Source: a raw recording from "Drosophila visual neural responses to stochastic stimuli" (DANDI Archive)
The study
The authors alter ion channel expression in single cell types of the fly's motion-detection circuit and ask how the timing of excitatory and inhibitory inputs relates to the speed tuning of the direction-selective T4 (light edge) and T5 (dark edge) cells. Mi4 is one of the inhibitory medulla inputs to T4.

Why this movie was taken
It is one of many recordings of neural activity during visual stimulation, here from a female control fly with no manipulation listed (Mi4_GC6f). Mi4 neurons in the optic lobe of the living fly express GCaMP6f (brighter when calcium rises), imaged by two-photon at 930 nm. One greyscale fluorescence panel. The clip is an excerpt of about 60 s (raw frames 725-1504 of 11577), 4 raw frames averaged per movie frame, so about 0.31 s apart, assuming the stated 13 Hz (the series header says 3 Hz, taken as an error). Fast changes are blurred by averaging. Lightly smoothed, fixed contrast, enlarged 2x; stored frames appear already motion-corrected, so black margins or jumps may occur; bleaching is not corrected. Horizontal stripes or uniform flicker are probably stray stimulus light. The stimulus shown and its times are not stored; scale is not recorded; the picture may be rotated or mirrored. The clip was not chosen for its content and may be uneventful.

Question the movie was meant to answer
How does calcium in Mi4 neurons vary over time and between parts of the field during a visual-stimulus session in a control fly?

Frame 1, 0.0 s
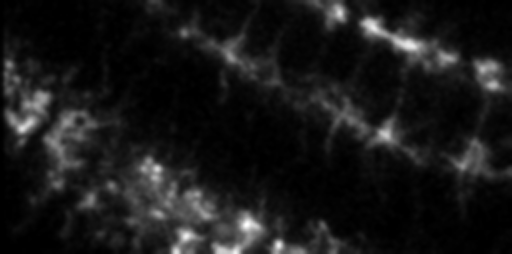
Mi4 neurons are columnar medulla cells, roughly one per visual column. Each sends a thin neurite through the medulla and branches in both distal and proximal layers. From other work, Mi4 is GABAergic, depolarizes to light increments with fairly slow, sustained kinetics, and inhibits T4 dendrites in layer M10 on the side that a preferred-direction stimulus reaches last. Its timing relative to faster excitation from Mi1 and Tm3 helps set T4's direction and speed tuning. Here GCaMP6f reports calcium entering Mi4 neurites, a slower proxy for voltage, in an unmanipulated control.

The Mi4 arbors form layers: a compact, beaded band, a parallel band of star-shaped branch points, and, across a sparsely innervated zone, a broader, clumped neuropil. Fine processes join the first two bands, as expected for radial neurites crossing between layers. The clumps may be varicosities where transmitter is released. Two bands of one arbor system and a third across a gap would suit Mi4's distal and proximal fields, but which side faces the eye is not certain.

The beaded band and some clumps are brightest, yet that could reflect denser membrane or more indicator as readily as higher calcium. This frame is therefore only a baseline for judging whether columns later respond separately or together.

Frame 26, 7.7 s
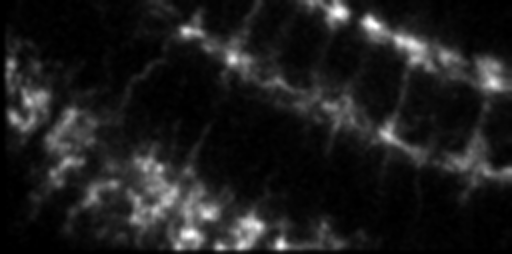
Mi4 calcium passes through the columns in order, as expected if something crosses the fly's visual field. In the broad neuropil, a tight cluster of clumps on the edge facing the sparse zone is bright at 1-2 s and falls by 3.4 s, as its adjoining patch and the beaded band also dim. The cluster then flares at 4.0-4.3 s with a fine branched process beside it. Activity moves on to the middle star-shaped twigs at 4.6 s, the inner beads by 4.9 s and the farthest beads and branch point at 5.2 s, and each falls quiet within about a second. The end branch point and its neurite flare separately at 6.2-6.8 s, while the cluster and the middle of the beaded band are dark.

An isolated bead and an elongated clump beside the cluster barely change, which argues against bleaching or a lamp change and shows that the beaded band's brightness was partly calcium. A bright feature moving across neighbouring receptive fields would probably produce this sequence, but the stimulus is unknown.

The cluster recovers from 7.1 s, before branch shapes change at 7.7 s as the tissue shifts, so most of that recovery is probably real.

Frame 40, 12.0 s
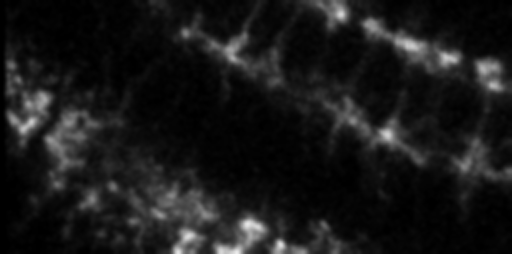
Mi4 calcium falls in one group of columns after another. At 8.3-9.2 s all three layers are bright together, so most of the imaged columns are probably driven. The tight edge cluster then loses about 40% of its signal between 9.2 and 9.8 s and stays low, although its adjoining patch remains bright until 11.1 s and falls only by 12.0 s. The middle of the beaded band follows, dropping by almost half between 11.4 and 12.3 s, while twigs beyond the large branch point brighten briefly at 11.7 s. The isolated bead and elongated clump hold steady.

The tissue shifts sharply at 10.2 s, when crossing neurites appear and outlines change in every layer, but the cluster was already falling before this and is still low when the shapes match again at 10.5 s. The decline is therefore probably real calcium.

Each local fall takes about a second or less, close to GCaMP6f's own decay, so depolarizing drive was probably withdrawn quickly but at different times in different columns, perhaps as darkness reached them in turn. If the clumps are M10 terminals, nearby T4 dendrites would probably be receiving less GABA.

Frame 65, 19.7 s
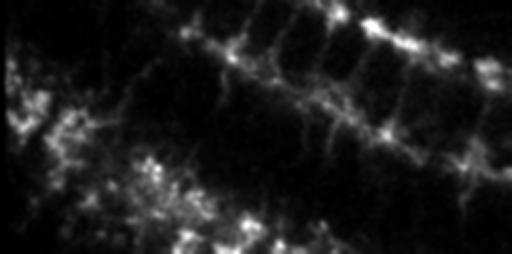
Mi4 calcium sweeps through the columns again, this time in the opposite order. The end branch point and its neurite flare first, at 12.6-13.2 s, while the edge cluster and most of the beaded band are dark. The farthest beads and branch point then light up at 13.5-13.8 s, the middle of the beaded band and the twigs near it at 14.2 s, and the middle star-shaped twigs at 14.5 s. The tight edge cluster flares at 14.8-15.4 s, followed by the fine branched process at 15.1 s. Arbor shapes hold and the isolated bead stays steady, so this is calcium. A feature moving across the visual field in the reverse direction would probably explain it.

The order of the layers reverses too: at 4-5 s the cluster led the beads, and now the beads lead the cluster. The delays between layers therefore cannot be conduction along single neurites; the plane probably cuts different columns in each layer.

The cluster relaxes by 16.3 s. Calcium then rises in all three layers together at 16.6-17.5 s, dips in the cluster at 18.2-19.1 s and is high again by 19.7 s, when light may have increased over many columns at once.

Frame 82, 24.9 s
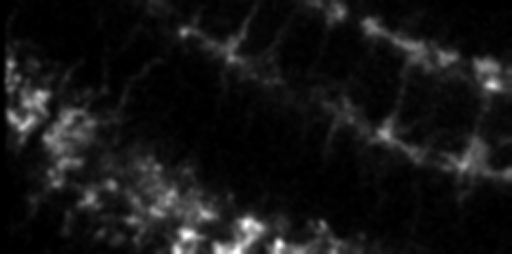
Mi4 calcium falls in steps, first in some columns and then across nearly all of them. Between 20.3 and 22.2 s the edge cluster, its adjoining patch, the inner beads and the middle star-shaped twigs lose much of their signal, while the end branch point and the farthest star-shaped arbor hold. The cluster, the end branch point and the inner bead partly recover at 23.1-24.0 s. From 24.3 to 24.9 s calcium drops in the end, forked and middle branch points, in the cluster and in the inner and middle beads, so the loss now spans columns and layers. The flanking clumps barely change throughout, so neither bleaching nor a lamp change fits.

The last drop takes under a second, close to GCaMP6f's own decay, and shapes still match well at 24.9 s, so these Mi4 cells probably lost depolarizing drive, perhaps as their part of the visual field darkened. The farthest columns already reverse at 24.9 s: the end bead and nearby star-shaped twigs brighten while the rest are at their dimmest. A similar dimming preceded the rises at 4.0 s and 13.8 s, so it may announce another passage of activity.

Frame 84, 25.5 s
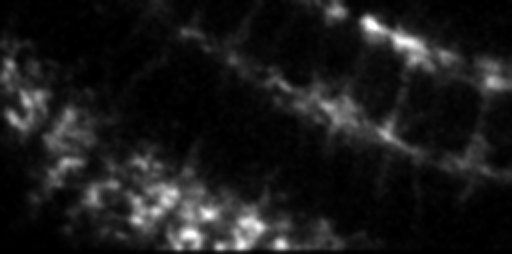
A rise in Mi4 calcium begins in the farthest columns and moves toward the middle ones while the tissue shifts through the focal plane. Twigs beyond the large branch point were brightening at 24.9 s and peak at 25.2 s. By 25.5 s the middle of the beaded band and the nearest star-shaped twigs have more than doubled, while the forked and end branch points stay dark and the tight edge cluster is only starting to recover. This is the same order as at 13.8-14.5 s, so successive columns are probably being driven in turn again.

Arbor shapes change in every layer at 25.2 s, the clumps turn ring-like and the margin moves. Clumps that normally stay steady brighten by about 20-30%, which gives the size of the focus effect. That is too small to explain the rise in the beaded band and twigs, and focus would not be expected to reproduce their order. The brighter edge clumps, by contrast, are largely a focus effect here.

The sharp dimming at 24.9 s came before the shift, so it still reads as a real loss of drive just ahead of the new activity.

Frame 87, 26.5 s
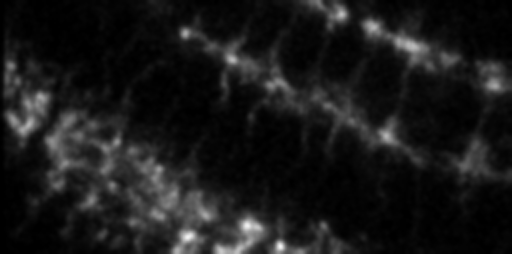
Mi4 activity completes its passage toward the columns near the end branch point, on top of continuing tissue motion. The middle star-shaped twigs flare to almost three times their usual level at 25.8 s, with the innermost bead. The tight edge cluster peaks at the same time, and the fine branched process beside it flares to about four times its usual level at 26.2 s, as the far twigs and the middle of the beaded band decline. By 26.5 s all of these are fading. This continues the order seen at 14.2-15.1 s, so columns are probably again being driven one after another.

The plane returns only at 26.5 s, when the ring-like clumps become a mesh once more, so fine shapes before then mix depth with activity. The shift at 10.2 s, however, left the middle twigs and the branched process almost unchanged. Focus alone is therefore unlikely to cause these flares, which also fall on a moving front.

The regained plane shows several roughly parallel neurites joining the two bands and others entering the sparse zone, supporting one neurite per visual column linking the layers.

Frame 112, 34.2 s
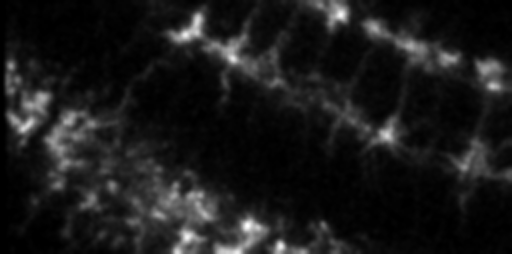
Mi4 calcium first flares in the end column, then rises and falls together across most columns. The end branch point and its neurite brighten to almost three times their usual level at 27.1-27.7 s, while the edge cluster and the beaded band are dim, so this column is driven separately about 1.5 s after the sweep. At 28.3-28.9 s calcium rises in all three layers at once.

From 29.2 to 31.4 s it declines steadily nearly everywhere: the end, forked and middle branch points fall to about half their usual level, and the beaded band and edge cluster to about 60-70%. Arbor shapes hold and the flanking clumps change by only about 10%, so this is probably a real, shared loss of drive, perhaps from darkening over much of the visual field. The tissue shift at 31.7-32.0 s comes only after the decline.

Calcium recovers together at 32.6-33.5 s. The end branch point then flares again at 33.8-34.2 s as the edge cluster and the middle beads dim. A thin neurite running from near it across the sparse zone brightens at the same time, as expected if calcium rises throughout one Mi4 cell.

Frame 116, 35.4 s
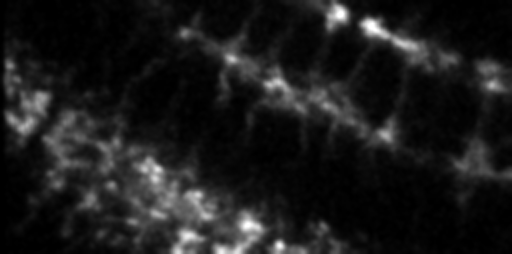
Mi4 activity shifts from the end column to the middle columns. The end branch point dims steadily from 34.2 to 35.4 s. At 34.8 s the fine branched process in the broad neuropil begins to brighten, and at 35.1 s it and the tight edge cluster flare within one frame, with a first patch of star-shaped twigs. By 35.4 s that process is already fading, while clumps farther along, more middle twigs, short neurites into the sparse zone and the inner beaded band strengthen. Neighbouring beads and clumps keep their places, so calcium explains this better than tissue motion.

Recruitment of successive columns suits light increments reaching them in turn, perhaps a moving bright edge, though the stimulus is unknown. The order matches that at 4.0-4.9 s and is the opposite of that at 25.2-26.2 s, so the same columns can be driven from either side. The lag between layers probably means that the plane cuts different cells in each, because at 25.2-26.2 s the beads led the branched process and now they follow it.

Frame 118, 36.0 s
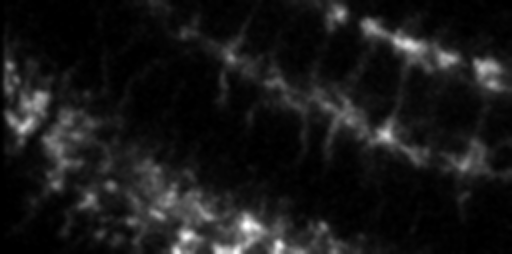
Mi4 activity keeps passing from column to column, away from the end branch point, while the columns it leaves fall quiet. In the beaded band, the inner segment is brightest at 35.4 s and the next segment at 35.7 s; by 36.0 s both have dimmed as the beads beyond them strengthen. The star-shaped band follows the same direction: its middle twigs fade while a farther branch point and twigs beyond it brighten. The first edge clumps of the broad neuropil also fade, but clumps farther along largely persist.

Most structures keep their places, so a calcium wave fits better than tissue motion, although a slight focus shift may add to the newly visible twigs. This strengthens the reading that successive columns are driven in turn, probably by something moving across the visual field. Because Mi4 responses are fairly sustained, such rapid decline suits a passing bright bar or patch, followed by darkening, better than the single bright edge I proposed.

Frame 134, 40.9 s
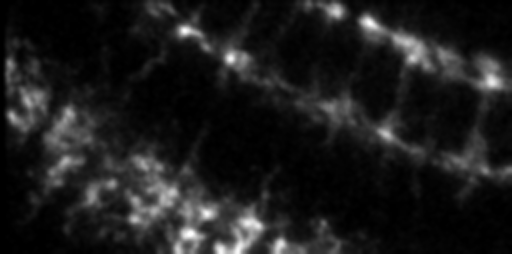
Mi4 calcium recovers slowly after a lull, without the sharp flares of the preceding sweep. Most columns are dim at 36.3-36.9 s. At 37.2-37.8 s the adjoining patch of broad-neuropil clumps and much of the beaded band brighten by about 10-40%. The tight edge cluster, nearer the end column, joins at 38.2 s and stays fairly bright to 39.4 s as the first patch fades. The end branch point rises over the same period, while the middle star-shaped twigs change little. By 40.0 s both patches are dim, although the beaded band persists.

Arbor shapes hold through most of this time, so it is probably calcium. The patches take turns, but the changes are small and slow, last a second or two and skip the middle twigs, unlike the brief flares that crossed every layer at 35-36 s. Local or broad light changes reaching some columns before others therefore fit better than one moving feature, though the stimulus is unknown.

At 40.9 s, beads and clumps change shape in all layers and crossing neurites appear, so the bright end branch point is probably largely a focus effect.

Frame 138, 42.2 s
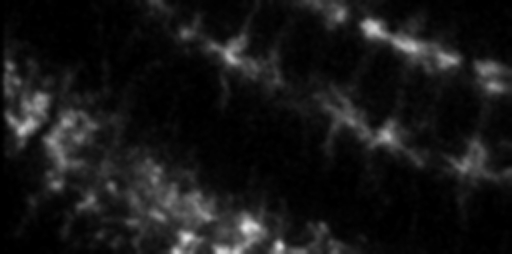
Mi4 calcium falls in most columns at once, most steeply in the tight edge cluster. The first step, to 41.2 s, is mostly tissue returning to its earlier plane: outlines change in every layer, the crossing neurites fade, and the end branch point shrinks at once, supporting my view that its brightness at 40.9 s was a focus effect.

From 41.2 s arbor shapes hold. The cluster is strong through 41.5 s, weaker by 41.8 s and about half as bright by 42.2 s. Over the same second the adjoining patch, the end branch point, the twigs beyond the large branch point and the inner bead lose a quarter to about 40%, and the other twigs and beads lose less. The isolated bead and elongated clump close to the cluster dim only slightly, which argues against bleaching or a lamp change.

A shared fall close to GCaMP6f's own decay suggests that many Mi4 cells lost depolarizing drive together, perhaps as much of the visual field darkened, as at 29.2-31.4 s. If the cluster lies in M10, local GABA release onto T4 would probably drop too.

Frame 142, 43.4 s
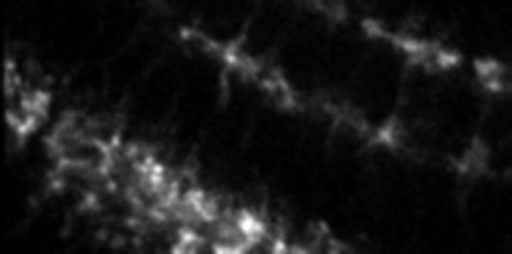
Mi4 calcium rebounds abruptly in the cluster that had just gone quiet. Its edge clumps stay faint through 42.8 s, then three neighbouring beads and a branched process beside them brighten within one frame, at 43.1 s. They stay bright at 43.4 s as the adjoining patch strengthens. The same beads were faintly visible in the same places at 42.2 s, and a nearby isolated bead barely changes, so calcium is a better explanation than tissue motion. These Mi4 terminals probably regained depolarizing drive, perhaps from a local light increment, after roughly a second with little.

The twigs beside the forked branch point of the star-shaped band brighten only at 43.4 s, one frame after the clumps. This repeats the lag seen at 35.1-35.4 s, which may mean that the plane cuts different columns in each layer. Meanwhile, twigs farther along that band and the inner part of the beaded band fade, as expected if other columns are losing input. If the clumps are in M10, GABA release onto nearby T4 dendrites would probably resume.

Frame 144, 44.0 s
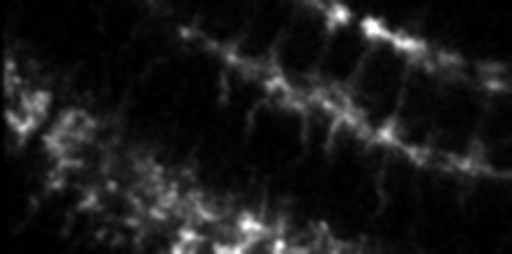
Mi4 activity passes to neighbouring columns, and the terminals that had just rebounded fall quiet again. The first edge clumps and branched process fade at 43.7 s and are weak by 44.0 s, so their calcium rise lasted less than a second, while clumps at both ends of the broad neuropil largely persist. Along the star-shaped band, the forked branch point dims as the next twigs brighten at 43.7 s, followed at 44.0 s by twigs beyond the next large branch point. The beaded band follows the same direction: one bead appears at 43.7 s, then the adjoining segment brightens sharply while its far part dims.

Beads and branch points mostly keep their places, favouring a calcium wave, although the many newly visible neurites could partly reflect focus. Several join the brightened bead segments to active twigs, as expected if calcium rises throughout individual Mi4 cells. The sequence resembles that at 35.1-36.0 s, making a moving bright feature more plausible than unrelated flicker, though the stimulus is unknown.

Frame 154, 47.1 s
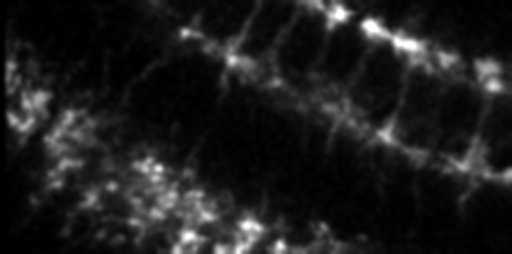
The wave of Mi4 activity finishes in the columns farthest from the end branch point, the end column then flares alone, and calcium afterwards rises in many columns together. At 44.3-44.6 s the farthest beads and branch point strengthen as the inner beaded band and middle star-shaped twigs fade. The end branch point and its neurite flare at 45.2-45.5 s, with the innermost bead, while the edge cluster and the middle of the beaded band are at their dimmest, and subside by 46.2 s. This separate flare, about 1.5-2 s after the sweep, repeats what followed the passages at 4-5 s and 25-26 s.

From 46.5 to 47.1 s calcium rises almost at once in the whole beaded band, the edge cluster, the adjoining patch, the far twigs and the forked branch point, and modestly in the middle twigs. No front crosses the field this time. Outlines hold and the clumps at the outer end of the broad neuropil stay steady, so this is probably a real increase in drive shared by many columns, perhaps from a general increase in light; the stimulus is unknown.

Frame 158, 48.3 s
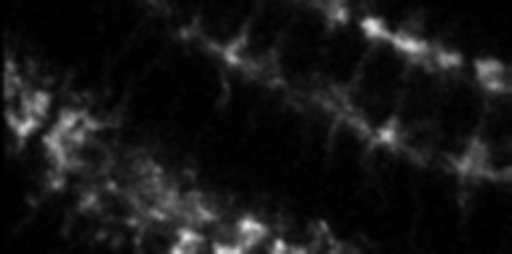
Mi4 calcium falls together across most columns, most sharply in the edge cluster that had just lit up, whose bright phase lasts only about a second. The cluster stays strong through 47.4 s, has dropped by almost half at 47.7-48.0 s and has almost merged with its surroundings by 48.3 s. The adjoining patch loses nearly as much, the forked branch point a quarter, and the end branch point, inner bead, and twigs beyond the large branch point nearly half; the middle of the beaded band dims less. Clumps beyond the cluster persist much better, so neither bleaching nor a lamp change explains the fall. The tissue shifts briefly at 47.7 s, when the cluster's outline changes, but the frames on either side match in shape, so most of the loss is probably real.

These cells have probably lost depolarizing drive together, perhaps to darkening over much of the visual field. The middle twigs do not brighten after the cluster, as they did at 35.4 s and 43.4 s. That is expected if two kinds of input act here: moving features that drive columns in turn, and slower changes that drive many columns at once.

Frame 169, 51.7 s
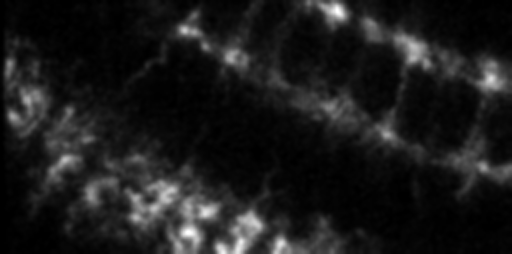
Mi4 cells stay quiet for about two seconds, then share another brief calcium rise. The tight edge cluster is faint through 49.8 s, and so are the end, forked and middle branch points and the inner bead. At 50.5 s the cluster, its adjoining patch, the forked branch point, the far twigs and much of the beaded band brighten nearly together. By 51.1 s the cluster and the inner and middle beads have faded back, while the adjoining patch and the middle star-shaped twigs hold their signal a little longer. Arbor shapes match throughout and the isolated bead changes by only about 10%, so this is probably calcium.

The near-simultaneous rise resembles that at 46.5-47.1 s rather than the ordered passage at 43.1-44.6 s. It would suit a brief increase in light over many columns, with small differences in how long each stays driven, although the stimulus is unknown.

At 51.7 s most of the change is probably tissue motion: clumps become ring-like, and outlines and neurites change in every layer, so the stronger broad neuropil is not secure evidence of more calcium.

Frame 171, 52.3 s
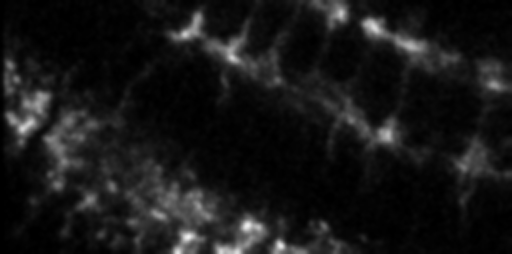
Mi4 calcium flares in the end column while the cells of the edge cluster stay quiet, just as the tissue settles back into its earlier plane. The end branch point and its neurite brighten at 51.7 s, reach about three times their usual level at 52.0 s and are still at twice that level, with the fork clearly outlined, at 52.3 s. Tissue shifts alone raised this branch point by less: at 32.0 s it hardly brightened, and at 40.9 s it did not quite double. The flare matches those near 6.5, 12.9, 27.4, 33.8 and 45.5 s, so this column probably received another brief increase in light. The tight edge cluster is dim throughout, as it was in those episodes.

The ring-like clumps of the broad neuropil break up into a dimmer mesh by 52.3 s. The same rings appeared at 25.2-26.2 s, so rings and mesh are probably different depths through the same terminal layer; remodelling would be far too slow.

Several roughly parallel neurites between the bands become clearer near the end column, as a strong one farther along fades. This fits a tilted plane cutting one radial neurite after another, and supports the columnar layout.

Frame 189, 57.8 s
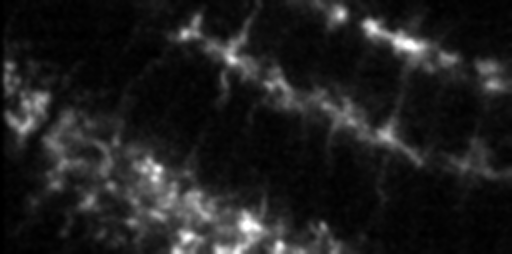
Mi4 activity crosses the columns once more, from the far end back toward the end column, and then settles into a different, lasting pattern. The farthest beads and branch point brighten at 52.9 s, the middle of the beaded band and the far twigs at 53.2 s, the middle star-shaped twigs at 53.5-53.8 s, and the tight edge cluster with its branched process at 53.8-54.2 s. This is the order seen at 13.8-15.1 s and the opposite of 43.1-44.6 s, so a feature probably moved the other way. The beads lead the cluster here but followed it at 43 s, so the layers are probably cut through different columns.

At 54.8 s a faint striped background, probably stray stimulus light, more than doubles within about two frames and stays high, which suggests that the display changed. From then on the end, forked and middle branch points and the branched process stay above their earlier level, while the far branch point and end beads sink to about half. The isolated bead and elongated clump hold, so a focus change is not the main cause. Some Mi4 columns probably now receive steady drive while others are held down. At 57.5-57.8 s most columns brighten together, including the cluster.

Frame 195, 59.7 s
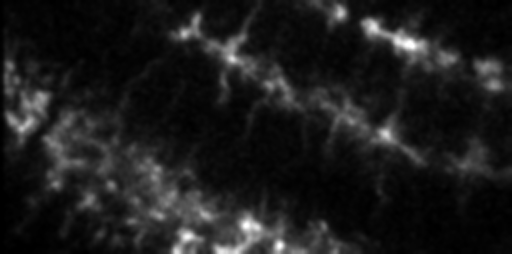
Mi4 columns keep the lasting pattern that began near 54.8 s, and the tight edge cluster falls quickly within it. The cluster is still strong at 58.2 s. Tissue motion changes shapes in every layer at 58.5-58.8 s, bringing crossing neurites into view, so those two frames say little about calcium. When the earlier plane returns at 59.1 s, the beads are still bright. They weaken by 59.4 s and are faint by 59.7 s, while the isolated bead and elongated clump nearby largely hold, so this loss is probably real. The adjoining patch also falls, by about a third.

A bright phase of about 1.6 s followed by a fall within about 0.6 s suggests that depolarizing drive persisted and then stopped abruptly, perhaps as those columns saw darkening.

Meanwhile the end, forked and middle branch points and the branched process remain above their usual level at 59.7 s, the far branch point and end beads remain low, and the middle of the beaded band hardly changes. The cluster therefore changes on top of a steady difference between columns, as expected if Mi4 holds a sustained response to local light, although the stimulus is unknown.

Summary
Mi4 neurons carry local light signals through the medulla in parallel columns. From other work, they are GABAergic and contact the base of T4 dendrites (PMC5435463), helping to set direction and speed tuning. GCaMP6f here shows radial neurites linking a beaded band, a star-shaped band and, across a sparse zone, a clumped neuropil, probably distal and proximal arbors (clearest at 47.1 s).

Calcium changed in three ways. First, six sweeps crossed neighbouring columns in all layers, each in about 1.2-1.5 s. Those at 4.0-5.2, 35.1-36.3 and 43.1-44.6 s ran away from the end branch point; those at 13.5-15.1, 24.9-26.2 and 52.9-54.2 s ran toward it. The end branch point flared separately 1.5-2 s before or after each. Second, between sweeps, many columns rose and fell together, as in the decline at 29.2-31.4 s and the rises at 46.5-47.1 and 50.5 s. Third, from 54.8 s columns near the end branch point stayed active while far ones stayed low. Light changes probably drove all three.

The tissue also moved between planes, most clearly at 10.2, 25.2-26.2, 32.0, 40.9 and 51.7 s. The sweep at 24.9-26.2 s overlaps such a shift but is too large and too ordered to be focus alone.

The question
The movie answers much of it. Mi4 calcium varies over half a second to several seconds, partly in sequence between columns and partly in common. Outside sweeps, an edge cluster and the middle of the beaded band rise and fall together (correlation 0.61); during sweeps they do not (-0.15), because the front reaches them at different times. An isolated bead and elongated clump nearby change far less, which argues against bleaching or a lamp change.

The movie cannot say which stimulus drove each change, assign patches to single cells, or measure GABA release. Averaging blurs fast kinetics, and one control fly gives no comparison with manipulated flies.

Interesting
1. The sweeps run both ways, and the end column's flare comes before or after a sweep in either direction. A feature moving in several directions could explain this; lateral interactions are less likely. The order is well supported, its cause moderately so. Test by aligning traces to the stimulus and mapping receptive fields.

2. The order of layers reverses with sweep direction: the edge cluster leads the beads at 43 s and follows them at 53-54 s. The delays are therefore probably positional, because the plane cuts different columns in each layer, and do not show conduction between arbors. Confidence is moderate to high. Test with sparse labelling and fast volumetric imaging of single Mi4 cells.

3. The lasting pattern begins as the striped background, probably stray stimulus light, more than doubles at 54.8 s. This suggests a new display and a sustained Mi4 response, as known for Mi4 (PMC12672718), although a slow focus drift could contribute. Confidence is moderate. Test with recorded stimulus times and longer static patterns.

